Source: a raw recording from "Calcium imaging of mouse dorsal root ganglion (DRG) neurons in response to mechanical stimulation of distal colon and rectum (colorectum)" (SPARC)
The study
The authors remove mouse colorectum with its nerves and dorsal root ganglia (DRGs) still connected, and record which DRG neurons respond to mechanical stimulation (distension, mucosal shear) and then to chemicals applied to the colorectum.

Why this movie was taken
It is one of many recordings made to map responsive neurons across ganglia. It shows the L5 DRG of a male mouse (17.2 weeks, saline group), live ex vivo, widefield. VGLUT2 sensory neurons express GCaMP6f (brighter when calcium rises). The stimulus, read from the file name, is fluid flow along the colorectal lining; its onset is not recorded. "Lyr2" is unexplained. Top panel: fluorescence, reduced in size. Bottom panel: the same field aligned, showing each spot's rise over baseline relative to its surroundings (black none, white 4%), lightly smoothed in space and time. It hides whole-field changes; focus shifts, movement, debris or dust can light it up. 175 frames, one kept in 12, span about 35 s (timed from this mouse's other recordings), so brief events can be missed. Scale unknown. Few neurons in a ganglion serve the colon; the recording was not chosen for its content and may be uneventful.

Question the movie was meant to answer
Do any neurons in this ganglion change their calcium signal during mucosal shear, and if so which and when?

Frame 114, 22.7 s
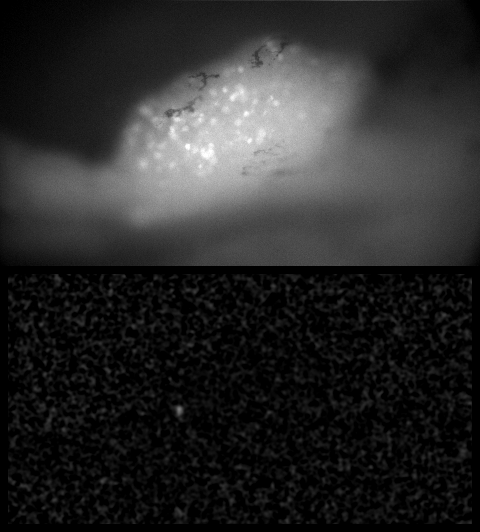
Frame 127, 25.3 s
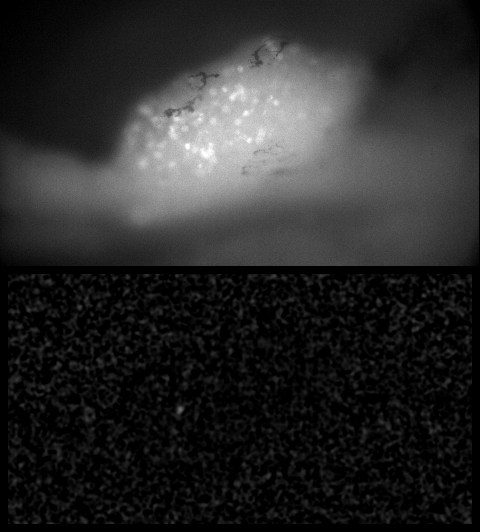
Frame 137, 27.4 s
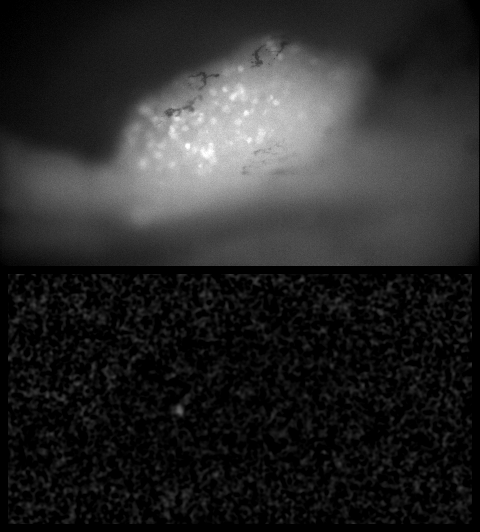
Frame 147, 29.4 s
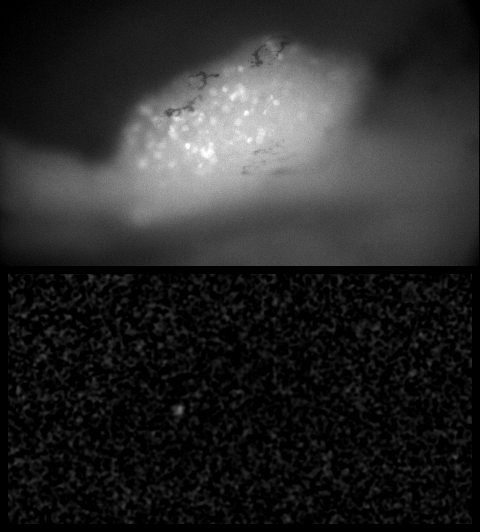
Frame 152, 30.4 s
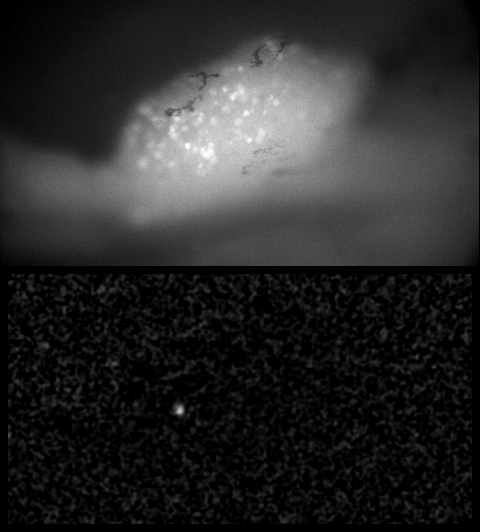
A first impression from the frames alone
One dim L5 VGLUT2 neuron probably fires for about 14 s while its bright neighbours stay quiet. The frames show a fixed, compact spot emerging at 18.5 s, fluctuating, nearing the 4% ceiling at 30.4-30.8 s and lost by 33.2 s. It has no matching dark partner, and the brighter somata beside it do not change, so calcium entry fits better than focus or movement. From established knowledge, one GCaMP6f transient ends in 1-2 s, so a rise this long implies repeated spikes. The earlier study cited in the notes found very few colorectal afferents in L5 and none that were flow-sensitive. A sustained flow response here would therefore be unusual, and the alternative is spontaneous firing or a non-colonic afferent. Widefield background from other depths probably dilutes the measured rise, so the true change may be larger.

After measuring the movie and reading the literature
One faint nerve cell flickers for 14 seconds
In one recording of a mouse sensory ganglion, one cell-sized spot that is invisible at rest brightened in at least two bursts over about 14 seconds while the cells around it stayed steady; it was most likely a nerve cell firing, but nothing here ties the firing to fluid flowing through the gut.

What is missing comes first. Nothing in the data tests whether flow caused this event: there is no stimulus log, no second shear movie at the same focus and no colonic tracing. The claim kept is one cell-sized event in one movie.

At about 19 s a patch of ganglion that cannot be told from its background at rest brightened, fell nearly to baseline at 28 s, rose to its maximum at 31 s and was gone by 33 s. It is in the raw fluorescence, up to 4.4% over a baseline with SD 0.28%, so alignment and surround subtraction did not make it. Searching 3,397 positions for any 3 s excursion at any time, this site gave 2.81% and the next 1.03%. None of 70 bright somata changed by more than 0.19%. The two bursts share a centre to 0.1 px. Movement is too small by about tenfold. Two measurements lean the other way: inside the second burst the trace correlates with sideways shift (-0.60) and blur (-0.50), although the first burst does not. One nearby site drifts down throughout, so 'quiet neighbours' is not strictly true.

The likeliest biology is calcium entry in one VGLUT2-lineage neuron firing in at least two bursts. Spikes are inferred from the group's report that one spike's signal lasts 1-2 s; with one frame in 12 kept they are not resolved.

Flow is the weaker cause. Tissue motion hints that the program starts near 4.8 s, which would put the cell 14 s late. In 2 of 4 movies of this ganglion some site changes before 4.6 s, though one lies on the edge of the tissue and the main movie has none. The cell was silent in 3 of 3 other movies, only one of them at the same focus. The other shear movie would have shown it with modest defocus but not with strong defocus. Its silence during distension fits either a mucosal afferent or intermittent firing unrelated to the colon. I put flow at about one in four.

The nearest paper, Guo 2019 (PMC6513768), found 7 of 791 colorectal afferents in L5, none flow-sensitive. One unlogged event does not contradict it. Ongoing activity in unstimulated DRG neurons is known, 10.2% of L4 neurons in control mice in PMC11017743. I did not find this cell in the passages read of the group's 2021 paper. Only the individual event is new. Logged flow and no-flow repeats at one focus, full frame rate and retrograde label would settle it.

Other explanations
(1) Flow-evoked mucosal afferent in L5 (about 25%, untested). For: fired in a shear trial, silent in the one same-focus distension movie; shear-evoked spikes are usually below 2 Hz. Against: late relative to presumed onset; not seen in the other shear movie, which could miss it if much defocused; 0 of 7 L5 colorectal afferents in Guo 2019 were flow-sensitive. (2) Focus or movement (about 4%). For: slow blur trend -0.49; slow vertical drift near 0.2 px at 18-23 s; correlations -0.60 (dx) and -0.50 (blur) inside the second burst. Against: no such relation in the first burst; gradient fit fails; 70 somata unchanged; shift too small by about tenfold. (3) Drifting debris (about 2%). Against: two appearances at one place to 0.1 px. (4) Satellite glia or non-spike calcium (about 6%). Against: VGLUT2 driver; disc rather than ring profile. (5) Processing: excluded for the bottom panel, since the raw trace shows it. Keeping one frame in 12 can hide fast spikes and could in principle alias a fast flicker, but multi-frame runs (lag-1 correlation 0.71 in the event, 0.11 in baseline) and equal means in odd and even frames (1.88%, 1.98%) give no sign of it. The deposited stack had already been shifted by whole pixels; those steps (23.1-26.1 s) do not coincide with either onset.

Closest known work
Nearest: PMC6513768 (Guo 2019, opened, passages). Same: colorectum-DRG preparation, VGLUT2/GCaMP6f line, shear stimulus. It reports 791 colorectal afferents, 7 (0.9%) in L5, all high-threshold muscular. Differs: here 1 cell with no stimulus log, so it does not contradict that count. PMC7991386 (Bian 2021, opened, passages): same group and rig, 456 afferents T12-S1; the text read does not give L5 shear cells. PMC11017743 (opened, passages): 10.2% of L4 DRG neurons in control mice classed as spontaneously active; differs in vivo, L4, GCaMP6s. Left as new: only this individual event.

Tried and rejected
Whether Lyr1 and Lyr2 are simultaneous planes: fast-motion correlations (dy, dx) -0.03 to 0.14 and different registration steps in the shear pair give no support, not decisive because the stacks were already shifted. Searched the other 3 movies for the main trace near the site: best local correlation 0.45-0.48, below each image's own maximum. Stimulus timing from blank edge strips: program-like steps near 4.7, 11, 16 and 17.5 s in distension, only suggestive in shear. Row 122, column 183: monotonic, falls here and rises in Lyr1_3, so slow focus change is as likely as calcium; not claimed. The scan finds other visible events in the other movies (Lyr2_2 131,230; 20200123 120,328), so a quiet result has meaning.

